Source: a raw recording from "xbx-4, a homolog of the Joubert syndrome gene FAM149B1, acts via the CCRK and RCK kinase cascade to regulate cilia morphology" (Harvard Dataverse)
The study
The authors study XBX-4, the worm homolog of the Joubert syndrome protein FAM149B1, in sensory cilia of wild-type worms and dyf-18 mutants (DYF-18 is the worm CCRK kinase). The deposit holds movies of amphid, phasmid and AWA cilia, kymographs and particle velocity measurements.

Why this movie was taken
It is one of several wild-type amphid recordings collected to look for movement of tagged XBX-4 in cilia. All recordings were deposited, including those filed as not moving or discarded, so movement should not be assumed. It shows the head of a live wild-type worm, full field 512 x 512 px, 0.133 µm per pixel. Grey is XBX-4::GFP, expressed from the xbx-4 promoter (promoter and tag order inferred from the file name); dendrites and tissue autofluorescence may also appear. Single plane, one channel (488 nm), 299 frames 0.301 s apart, 0 to 89.6 s. No stimulus is recorded; age, immobilisation and orientation are unknown. Frames are lightly smoothed, with fixed contrast, gamma 0.5 and no bleach correction; bright spots may clip. The stack was probably motion-aligned, so shifting black borders and whole-image jumps or rotations may be artefacts.

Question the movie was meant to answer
Does XBX-4::GFP move along wild-type amphid cilia, and if so, where, in which direction and how fast?

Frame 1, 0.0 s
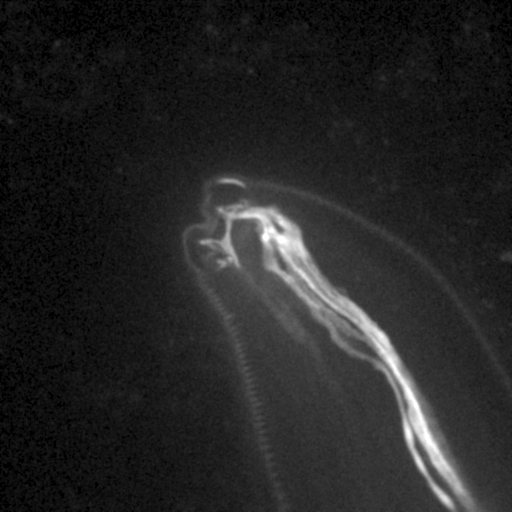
The amphid is the worm's main head sense organ: on each side, twelve sensory neurons send dendrites forward to the nose. Eight place their cilia in a glial channel that opens to the outside, and four embed theirs in the surrounding glia (PMC13732483). In amphid cilia, kinesin-II and OSM-3 together carry intraflagellar transport (IFT) trains outward at about 0.75 µm/s in the middle segment and 1.2-1.3 µm/s farther out, and dynein returns them at roughly 1.1-1.4 µm/s (PMC3112216). DYF-18 belongs to a kinase pathway that restrains cilium length, partly through this transport (PMC9391949). The experiment asks whether XBX-4, a Joubert syndrome protein homolog, travels like IFT cargo, or is instead held in place or spread through the cytoplasm.

Here XBX-4::GFP fills several bundled neurites running back from the nose. Since amphid cilia are only several micrometres long and this bundle extends for tens, most of it must be dendrite; one strand separates from its neighbours and rejoins them. Two especially bright patches sit side by side where the bundle bends behind the lips, one on its inner edge and one about 2 µm farther out. The cilia and their bases probably lie here and beyond, but no marker defines that boundary. A much fainter second process runs back from the far side of the mouth, mostly out of focus. The lip outlines and ridged body wall are probably autofluorescent cuticle. The dendritic signal is largely continuous, suggesting an abundant soluble or broadly distributed pool, which could hide faint moving particles. A single frame cannot show movement.

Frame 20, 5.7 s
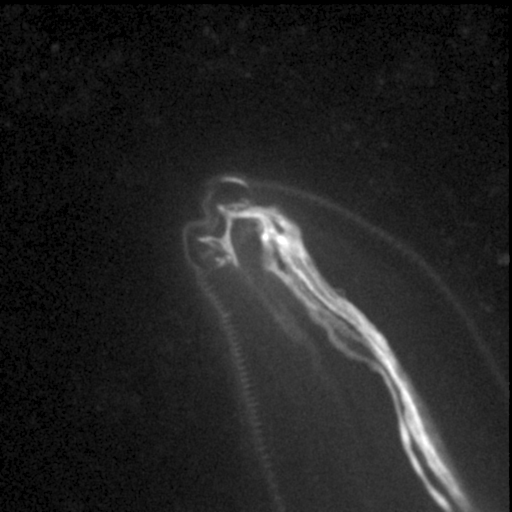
XBX-4::GFP keeps essentially the same distribution over these 5.7 s. The brightest patches at the anterior bend hold their places relative to the surrounding neurites, as does the swelling on the dendrite that runs beside the main bundle. A particle moving at typical IFT speeds would cover about 3-7 µm in this time, much of a channel cilium's length, so these patches are not single travelling trains. They more likely mark retained protein, locally thicker neurite or overlapping processes. The frames cannot tell these apart.

The dendrites also keep their continuous signal, consistent with a well-mixed pool. Molecules could diffuse or exchange quickly within such a pool without changing its brightness. Transport of a small XBX-4 fraction therefore remains possible, hidden by that pool and the overlapping neurites. The posterior bundle and both body-wall edges swing slightly together while the nose stays put, which reflects head motion or image alignment, not protein transport.

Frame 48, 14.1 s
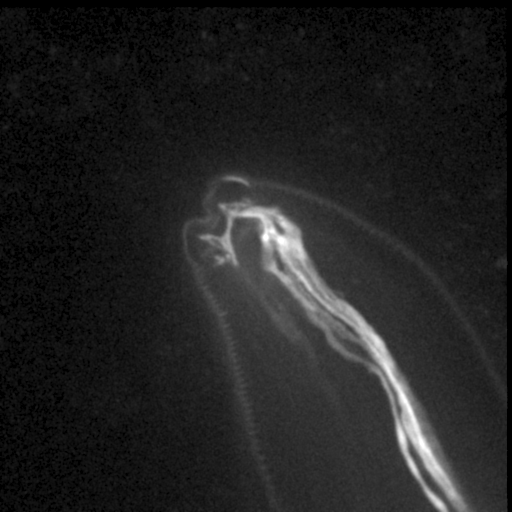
XBX-4::GFP remains at an apparent steady state, with no visible net build-up toward the cilia or loss from the dendrites over these 8.4 s. The bright patches behind the lips, the looping strand and the swelling on the side dendrite all keep their places along the neurites. Cargo moving at IFT speeds would have covered about 4-11 µm, so the swelling is also unlikely to be a steadily travelling packet; local widening of the dendrite or retained protein fits better.

This stability does not mean that individual molecules are still. Diffusion, or balanced traffic in both directions, could maintain the same profile, and faint trains within the crowded ciliary region would be hard to separate from the surrounding pool. The slight sideways shift of the posterior bundle is shared by the cuticle, so it again reflects head motion or alignment, and gives no evidence of XBX-4 transport.

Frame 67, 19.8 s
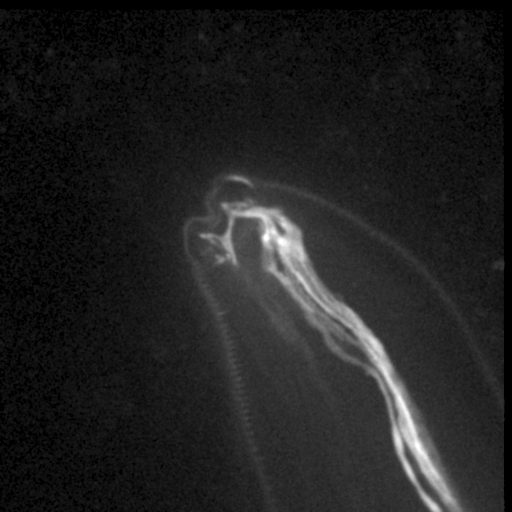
XBX-4::GFP stays at steady state in these amphid neurons, with no visible redistribution between the dendrites and the presumed ciliary region behind the lips. The bright patches, the looping strand and the swelling on the side dendrite still keep their places, now for about 20 s. That is long enough for an IFT train to run the length of a channel cilium, so these features look like lasting neurite structure or retained protein.

Even between views about a second apart, no distinct particle can be followed along a dendrite. This fits a dendritic supply that is mostly soluble and slow to change overall, probably with cilia drawing little from it on this timescale. It does not rule out faint trains inside the crowded cilia.

The posterior bundle keeps swinging in the same direction, by another 0.7 µm, mostly in the last two seconds. The cuticle swings with it while the nose stays put, so this is head bending or alignment, not transport.

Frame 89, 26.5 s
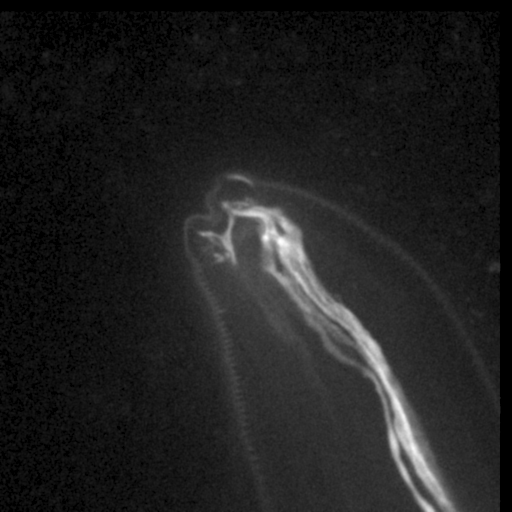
XBX-4::GFP again shows no visible redistribution over these 6.7 s: dendrites, side swelling and bright patches keep their relative pattern, and no particle can be followed between them. An IFT train would have covered about 3-9 µm, so the dominant signal is not one moving cohort.

The anatomy offers a tentative map. The brightest patches lie roughly 8 µm, along the bent path, from where the signal ends beneath the lips, close to the known length of amphid channel cilia. They could therefore be ciliary bases, with the strand crossing toward the lips containing cilia. If so, XBX-4 occupies both compartments, and the patches could reflect retention at the base or simply overlapping dendrite endings. A ciliary-base marker would be needed to decide. The strand stays continuously labelled, so any trains within it remain hard to distinguish.

The posterior bundle and cuticle shift together, so that displacement is not protein transport.

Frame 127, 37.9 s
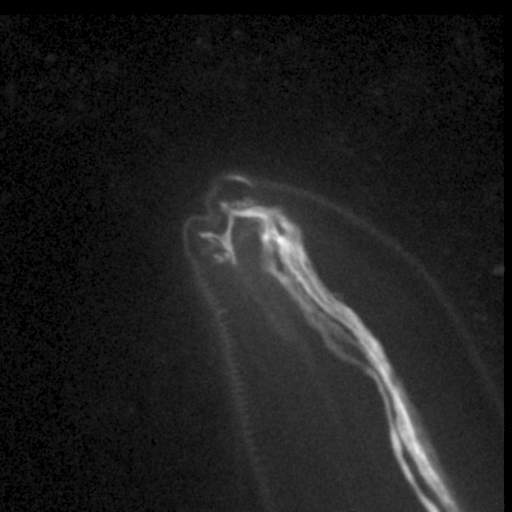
XBX-4::GFP keeps the same spatial pattern over these 11.4 s while the whole head dims by about a tenth. The dendrites, the looping strand, the swelling on the side dendrite and the bright patches all keep their places. Dendrites and endings fade together, as in bleaching, so nothing suggests protein passing from one to the other. The inner-edge patch fades faster than its outer neighbour, which probably means it is also leaving focus.

The strand running from the patches toward the lips offers one tentative sign of transport. Until about 29 s a faint brightening in it advances lipward at about 0.6 µm/s, covering roughly 2 µm. That direction and speed fit an IFT train in the middle segment, where about 0.75 µm/s is usual (PMC3112216). It is only slightly brighter than the local pool, and chance fluctuations can occasionally produce a streak this strong, so it is a candidate and not a proven particle.

The short branched endings across the mouth keep their shape. They may be sensory endings, possibly cilia, though their cell identity is unknown. If they are cilia, XBX-4 persists there too without visible turnover.

The posterior bundle's small displacement is shared by the cuticle and gives no evidence of transport.

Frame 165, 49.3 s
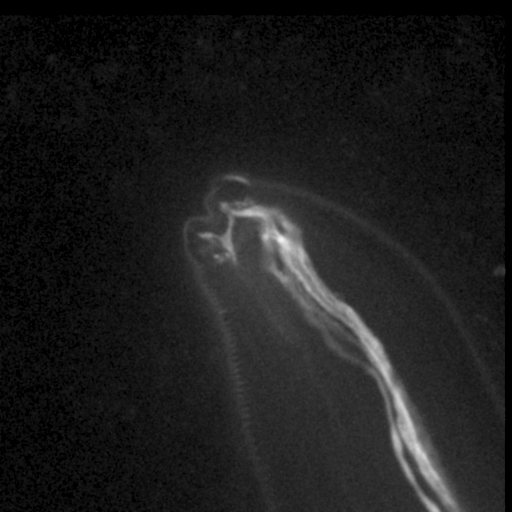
XBX-4::GFP keeps its pattern for another 11.4 s, with the patches behind the lips, the swelling and the dendrite bundle all holding their places. The head as a whole dims by about another tenth, probably mainly bleaching. The inner-edge patch and the looping strand lose more, about 20% and 15%, and the faint deeper process blurs too. No neighbouring region gains signal, so these deeper structures are probably also drifting out of focus; nothing suggests protein leaving.

The persistence narrows what the patches can be. A freely diffusing cytosolic protein of this size would probably spread several micrometres in 10 s, so a local excess of soluble XBX-4 should even out. Patches lasting nearly 50 s therefore suggest either more neurite volume in the light path, from widening or overlap, or XBX-4 held by slowly exchanging binding sites. Photobleaching recovery or a volume marker could separate these.

No directed particle stands out along the dendrites. Fluctuations in the strand toward the lips still tend to drift lipward at about 0.5-0.8 µm/s, but they are too weak to separate into particles.

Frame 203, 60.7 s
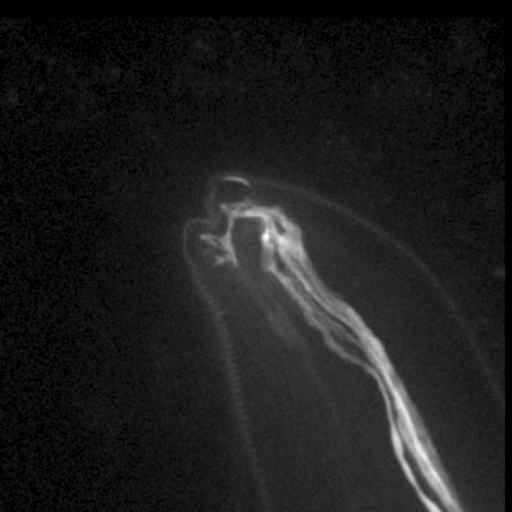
The amphid neurons show no convincing XBX-4 transport here; instead, the depth of the head in focus probably changed. XBX-4::GFP keeps its familiar pattern and goes on fading until about 58.5 s. By 60.7 s the looping strand, the side dendrite and part of the branched mouth endings have brightened or sharpened together, the faint deeper process is clearer, and outer dendrites behind the endings have dimmed. Transport would not affect separate neurites at once, so a slight head roll or axial drift explains this better.

Behind the lips, the inner-edge XBX-4 patch now outshines its outer neighbour about 2 µm away. It is not a newcomer: it has been visible at the same place from the start and had faded more than its neighbour. Its return is therefore best read as one ending, possibly a ciliary base, coming back into focus beside another at a different depth. Such spacing is plausible, because the bases of different amphid cilia lie at different positions; those of ADF and ADL are about 4 µm apart (PMC13732483).

The head as a whole regains part of the signal it had lost, so the earlier dimming combined bleaching with defocus.

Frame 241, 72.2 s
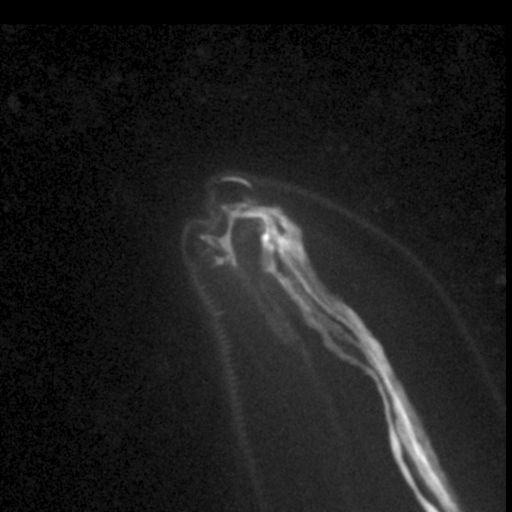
The XBX-4::GFP pattern settles by about 61.5 s and is then stable at this new depth, which supports the refocusing explanation. The bright spot on the inner edge of the bundle stays in place among the neighbouring endings, as it has since the start, while IFT cargo would have covered about 6-15 µm in these 11.5 s alone. It is therefore not a train caught in passing, and is better read as a lasting dendrite ending, possibly a ciliary base, or as overlapping processes.

The faint deeper process also persists, with a wider stretch behind the mouth made of two strands. It runs back from the strand on the far side of the mouth, beside the branched endings. In other wild-type recordings from this study a second dendrite bundle runs directly into the same kind of far-side strand, so that strand and perhaps the branches probably belong to the opposite amphid or another head sense organ. The strand arching from the bright patches to the lips would then be the better place to look for this bundle's cilia.

No particle can be followed along the separated dendrites. The slight posterior swing is shared by the cuticle, so it is not transport.

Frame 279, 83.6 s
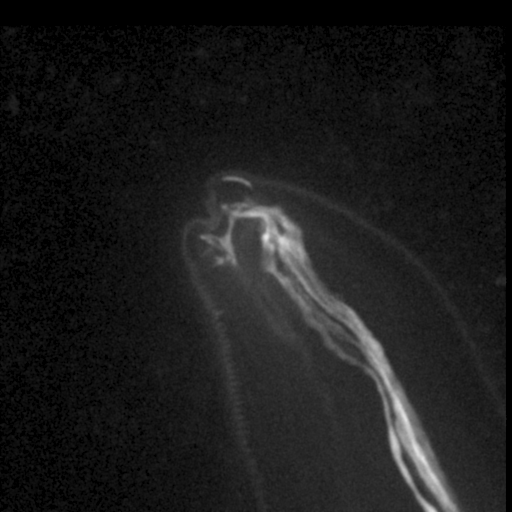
XBX-4::GFP stays at steady state in the amphid dendrites and their endings, with no directed particle visible over these 11.4 s. The inner-edge spot behind the lips still keeps the place it has held since the start, strengthening the case for a lasting ending or overlap. It dims by nearly a fifth by 83.6 s, while the head as a whole loses about 8% and the faint deeper process blurs. No neighbouring stretch gains signal, so bleaching plus a small focus change explains this better than protein leaving.

The separated dendrites are the clearest test, because they overlap least. Their signal stays continuous, with no packet advancing toward the nose, so any XBX-4 moving there is probably diffusing or too faint to stand out. The lipward drift of faint fluctuations in the presumed cilia is no longer detectable since the refocusing, though the dimmer signal makes it harder to see. XBX-4 could influence cilia from a soluble or base-held pool without riding IFT trains, but this recording cannot distinguish that from weak transport.

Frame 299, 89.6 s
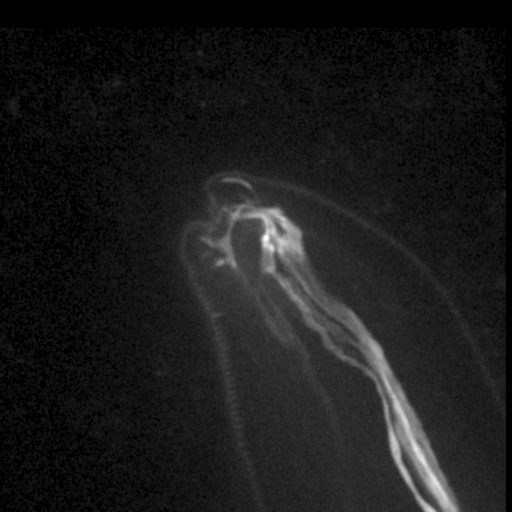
The head probably shifted depth again, and XBX-4::GFP itself shows no directed movement. Between 86.6 and 87.5 s the inner-edge spot behind the lips and the faint deeper process both brighten, while outer dendrites just behind the endings blur; the new pattern then holds to the end. Simultaneous gain and loss in separate neurites fits refocusing, and the spot's return at the same place supports the earlier view that its dimming was not protein leaving.

The two strands of the deeper process sharpen again around its wider stretch, continuing backward as a thin line. It is therefore probably a second small group of XBX-4-containing neurites, perhaps from the opposite amphid, though their identity remains unproven.

Across 90 s, XBX-4 persists along dendrites and at their endings without a clearly trackable particle. This argues against conspicuous transport in the separated dendrites. In the presumed cilia, faint lipward drift at about 0.5-0.8 µm/s before 58 s remains a tentative sign of weak IFT-like transport.

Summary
Amphid neurons receive chemical and other cues through cilia at the nose, built and maintained by IFT. Here XBX-4::GFP fills their dendrites almost continuously and extends into bright endings behind the lips, probably including ciliary bases and cilia. From 0 to about 58.5 s the pattern is essentially steady: two bright patches about 2 µm apart, the looping strand and a side-dendrite swelling keep their places, with no visible shift of protein between dendrites and endings. Total signal falls by about 40% in that time, mainly bleaching, and the inner patch and deeper process fade fastest because they also leave focus. Between about 58.5 and 61.5 s several neurites sharpen together, outer dendrites dim and the inner patch, present from the start, becomes the brightest; a change in depth explains this best. Another refocusing follows at 86.6-87.5 s. The simplest model is a large soluble or broadly distributed dendritic pool, plus retained protein or overlapping processes at the endings. Molecules may still diffuse or exchange within this steady profile.

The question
Partly answered. In the separated dendrites no XBX-4::GFP particle could be followed, even at the full frame rate. In the looping dendrite, frequent packets moving at about 0.7 µm/s and only 4% brighter than the local signal should have been detectable there, so conspicuous transport at that speed is unlikely. In the strand running from the bright patches to the lips, the presumed cilia, faint fluctuations drift toward the lips more than toward the base, at about 0.5-0.8 µm/s, from 0 to 58 s. The clearest candidate covers about 2 µm between roughly 25 and 29 s. That direction and speed resemble IFT in the middle segment (about 0.75 µm/s, PMC3112216), but the fluctuations are only about 2% of the local signal, vary between time blocks, do not appear in adjacent lines and vanish after the refocusing; a weak similar bias also appears in part of the dendrite bundle. I regard outward transport of a small XBX-4 fraction as possible and unproven, and saw no convincing return movement. Most XBX-4 shows no directed transport.

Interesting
1. XBX-4 is concentrated in lasting spots behind the lips. They could be ciliary bases holding XBX-4, or simply thick or overlapping endings. Persistence is clear, but retention is only a moderate possibility. A transition-zone or basal-body marker, a soluble volume marker and photobleaching recovery would distinguish these.

2. A deeper process, present throughout and resolved at times into two strands, runs back from the far side of the mouth. Other wild-type recordings from this study show a second dendrite bundle entering a similar far-side strand, so it probably belongs to the opposite amphid or another sensory organ that contains XBX-4. I am confident the process is real, and less sure of its identity. A z-stack with neuron-specific markers or dye filling would test this.

3. XBX-4 seems abundant throughout dendrites rather than confined to cilia. It could act there, perhaps before cargo enters the cilium, or merely reflect overexpression. In phasmid neurons, IFT subcomplexes ride dendritic vesicles at nearly 2 µm/s while BBSomes diffuse to the base (PMC11970479); XBX-4 looks more like the diffusing case here, though this is a guess. Endogenous tagging and targeted depletion or tethering, with cilium length and IFT as readouts, could test it.

